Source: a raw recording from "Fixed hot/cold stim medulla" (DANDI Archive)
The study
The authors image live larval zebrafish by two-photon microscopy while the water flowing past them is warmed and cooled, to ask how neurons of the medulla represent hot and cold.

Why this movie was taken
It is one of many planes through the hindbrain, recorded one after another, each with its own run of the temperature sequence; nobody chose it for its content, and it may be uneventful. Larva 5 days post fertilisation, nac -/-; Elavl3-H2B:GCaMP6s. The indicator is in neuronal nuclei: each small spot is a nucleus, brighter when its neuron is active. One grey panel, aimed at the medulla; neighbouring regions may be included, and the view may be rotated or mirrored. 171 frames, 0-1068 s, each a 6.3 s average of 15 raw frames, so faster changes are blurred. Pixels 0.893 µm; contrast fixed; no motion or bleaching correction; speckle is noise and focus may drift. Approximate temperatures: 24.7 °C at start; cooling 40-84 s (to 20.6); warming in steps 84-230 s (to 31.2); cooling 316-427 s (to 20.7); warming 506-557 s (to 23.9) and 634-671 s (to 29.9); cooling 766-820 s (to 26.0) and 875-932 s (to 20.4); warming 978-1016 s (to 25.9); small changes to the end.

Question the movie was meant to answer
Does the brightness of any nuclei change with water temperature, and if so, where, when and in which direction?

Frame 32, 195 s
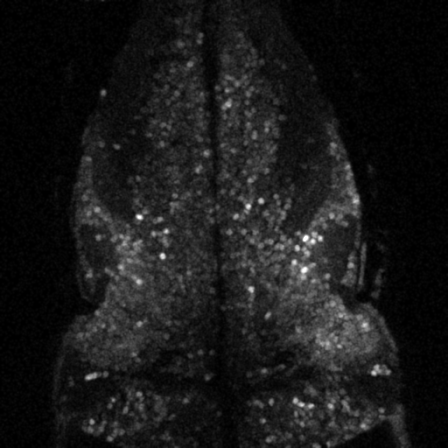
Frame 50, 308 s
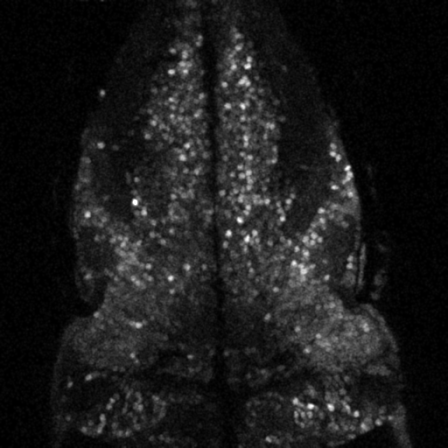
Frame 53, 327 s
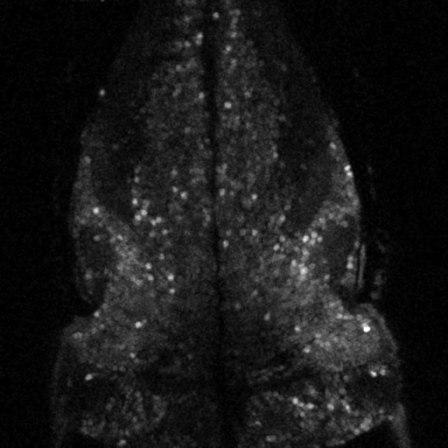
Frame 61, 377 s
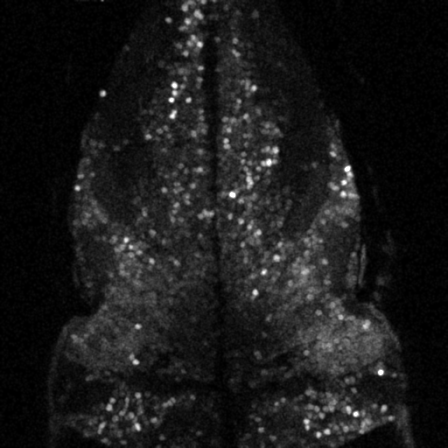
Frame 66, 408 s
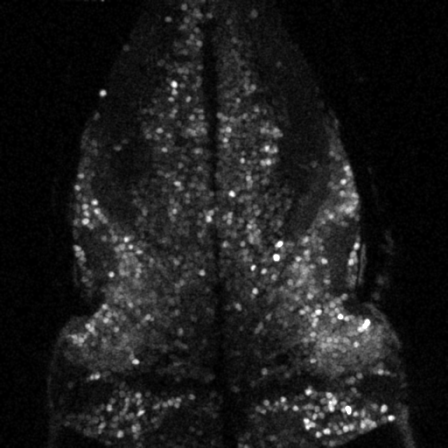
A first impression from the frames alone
Two warm-related groups with different operating ranges: one already bright near 24 °C, one joining only in hot water. The lateral cluster is bright from about 113 s, near 24 °C, and remains visible at 553-666 s. A compact set at the medial border of the neuropil is conspicuous only in hotter water (207-308 s, 697-760 s) and is near baseline in the cold and at 836-880 s. Its return on the second hot plateau at the same anatomical place argues against chance. This suggests range fractionation among warm neurons, or a separate population for noxious or near-noxious warmth. The caution is that the focal plane also moves with temperature, so the hot-only set could partly be nuclei brought into focus.

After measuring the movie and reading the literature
Hot-only nuclei, plus some tied to recent warming
In a fish larva's hindbrain and its surroundings, one set of nerve cells lights up only when the water is near 30 °C, while a smaller scattered set is already bright at 24 °C, seemingly only when the water was just warmed from cold, although slight focus movement explains part of this.

What failed comes first: the history effect below did not repeat in the second animal (10 of 20 nuclei), and focus could be matched in only one plane, with three frames against three.

The larva was warmed twice from about 20 to about 30 °C with a pause near 24 °C. Of 113 warm-excited nuclei in the field, 41 were hot-only in both cycles: near baseline at 24 °C (dF/F 0.32 and 0.35), intermediate at 28 °C, strongly active at 30-31 °C (2.27 and 1.89). They include nuclei on the medial border of the neuropil, as the first reader saw. Focus was equal at 24 and 30 °C in the second cycle, so focus does not make this set. It repeats in two more planes of the fish and in fish 94 (91 nuclei).

The second group is only partly as described. The lateral cluster as a body does not separate warm from cold. Instead, 24 scattered nuclei, 11 of them in the named area, are as bright at 24 °C as in hot water, and 48 more fit neither group. These 24 are not simply low-threshold: they are dim at 24.7 °C at the start and at 25 °C after cooling, yet bright at 26 °C after warming. At matched focus 21 of 24 show this, 10 of 11 in the named area, and 27 of 31 when nuclei are chosen from the first cycle alone. Non-warm nuclei do not (265 of 602).

Much speaks for caution. Focus moves with temperature, and this group follows it: its signal rises in 22 of 24 nuclei while the water cools, as focus recovers, and its switch-off coincides with a focus shift. An apparent reversed hysteresis, on near 22-23 and off near 28-30 °C, is therefore not established. Hot-only nuclei also show a smaller up/down difference in the matched frames (27 of 41). In planes 10 and 14 the effect appears (23/23, 34/35) but without focus matching.

Could processing have made this? Each frame averages 15 raw frames without motion correction, so motion within a frame can smear but not invent a minute-long response at one place; uncorrected depth change can, and is the main threat. Fixed contrast and low saturation exclude display scaling. The cold-referenced dF/F depends on baseline, but group comparisons are within nuclei.

Seen: hot-only nuclei, and a history-dependent difference in one fish. Untested: cause, behaviour, noxious coding, discrete classes. The nearest opened paper, on the fly (PMC10624821), already has level and change channels side by side. This is a modest new case of a known kind.

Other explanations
(a) Absolute-threshold range fractionation (first reader). For: graded steps 24, 28, 31 °C; 48 of 113 nuclei are neither A nor B, as a continuum would give; fish 94 shows no up/down difference (10/20). Against: A dim at 24.7 °C at the start and 25 °C after cooling, bright at 26 °C after warming. As the whole story 0.2.
(b) Focus artefact. For: A's mean correlates with the proxy (-0.58; -0.94 within 432-505 s); boxed A's mean is explained by motion alone at R2 0.49 against 0.14 for heat; A rises during cooling as focus recovers (22/24); plane 10's up and down frames lie at different focus (0.40-0.44 v 0.33); across all nuclei large 24b/25dn changes are symmetric (70 v 71). Against: the focus-matched test in the main plane; non-warm nuclei do not share it (265/602 up, median -0.04). As the main cause: B 0.03, A 0.35.
(c) Heat-evoked swimming or arousal drives the hot-only set. For: fluctuating plateaus, smeared hot frames in fish 94. Against: graded fall during cooling. Not testable here: 0.25.
(d) Direct temperature effect on GCaMP. Against: 64 nuclei correlate positively and 234 negatively. 0.02.
(e) A noxious-heat population: no water above about 31 °C in this fish; cannot tell.

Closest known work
Nearest opened: PMC10624821 (passages), Drosophila second-order thermosensory neurons: 'thermometer' cells scaling with absolute temperature beside ON cells tracking rate of change. Same: level-like and change-like thermal channels together. Differs: insect; those ON cells answer heating and cooling alike and briefly, whereas A answers warming and lasts about a minute or more. What is left as new is the vertebrate setting and the direction-dependent, sustained form, in one fish.
PMC5142811 (passages), C. elegans whole-brain thermal screen: AWC answers fast or high heat; no up/down comparison seen.
PMC12633415 (passages), zebrafish nociception: 31.5 °C only mildly aversive; no hindbrain tuning.
PMC11584107 (opened, no thermal match). PMC4843090 (search summary only).
Recalled leads, not opened: Haesemeyer and colleagues (larval zebrafish heat-responsive hindbrain types), Ran and colleagues (mouse spinal heat and cold coding). If as recalled, these reduce the novelty further.

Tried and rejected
Lateral-cluster average: does not separate warm from cold. Spatial segregation: none here; weak in plane 10 (p=0.04) and 14 (p=0.02), stronger in fish 94 (p=0.002). First focus index on all pixels was confounded by activity; rebuilt on weakly modulated pixels. Plane 10 sampled at plane-9 positions: A flat (0.27 at 24a, 0.28 at 30b), B weakly hot-driven (0.29, 0.57); state-matched planes correlate about 0.2-0.3, so mostly different nuclei, and hot-only nuclei are not steadily bright next door. Focus matching in plane 10: no overlapping frames. Reversed on/off temperatures as proof of hysteresis: withdrawn, since focus moves during the fall; also only 20/35 reversed in both cycles in plane 14, and 15/20 in fish 94, which shows no up/down difference. B's up/down symmetry at 28 °C: fails in plane 14, where 36 of 42 are brighter on cooling.

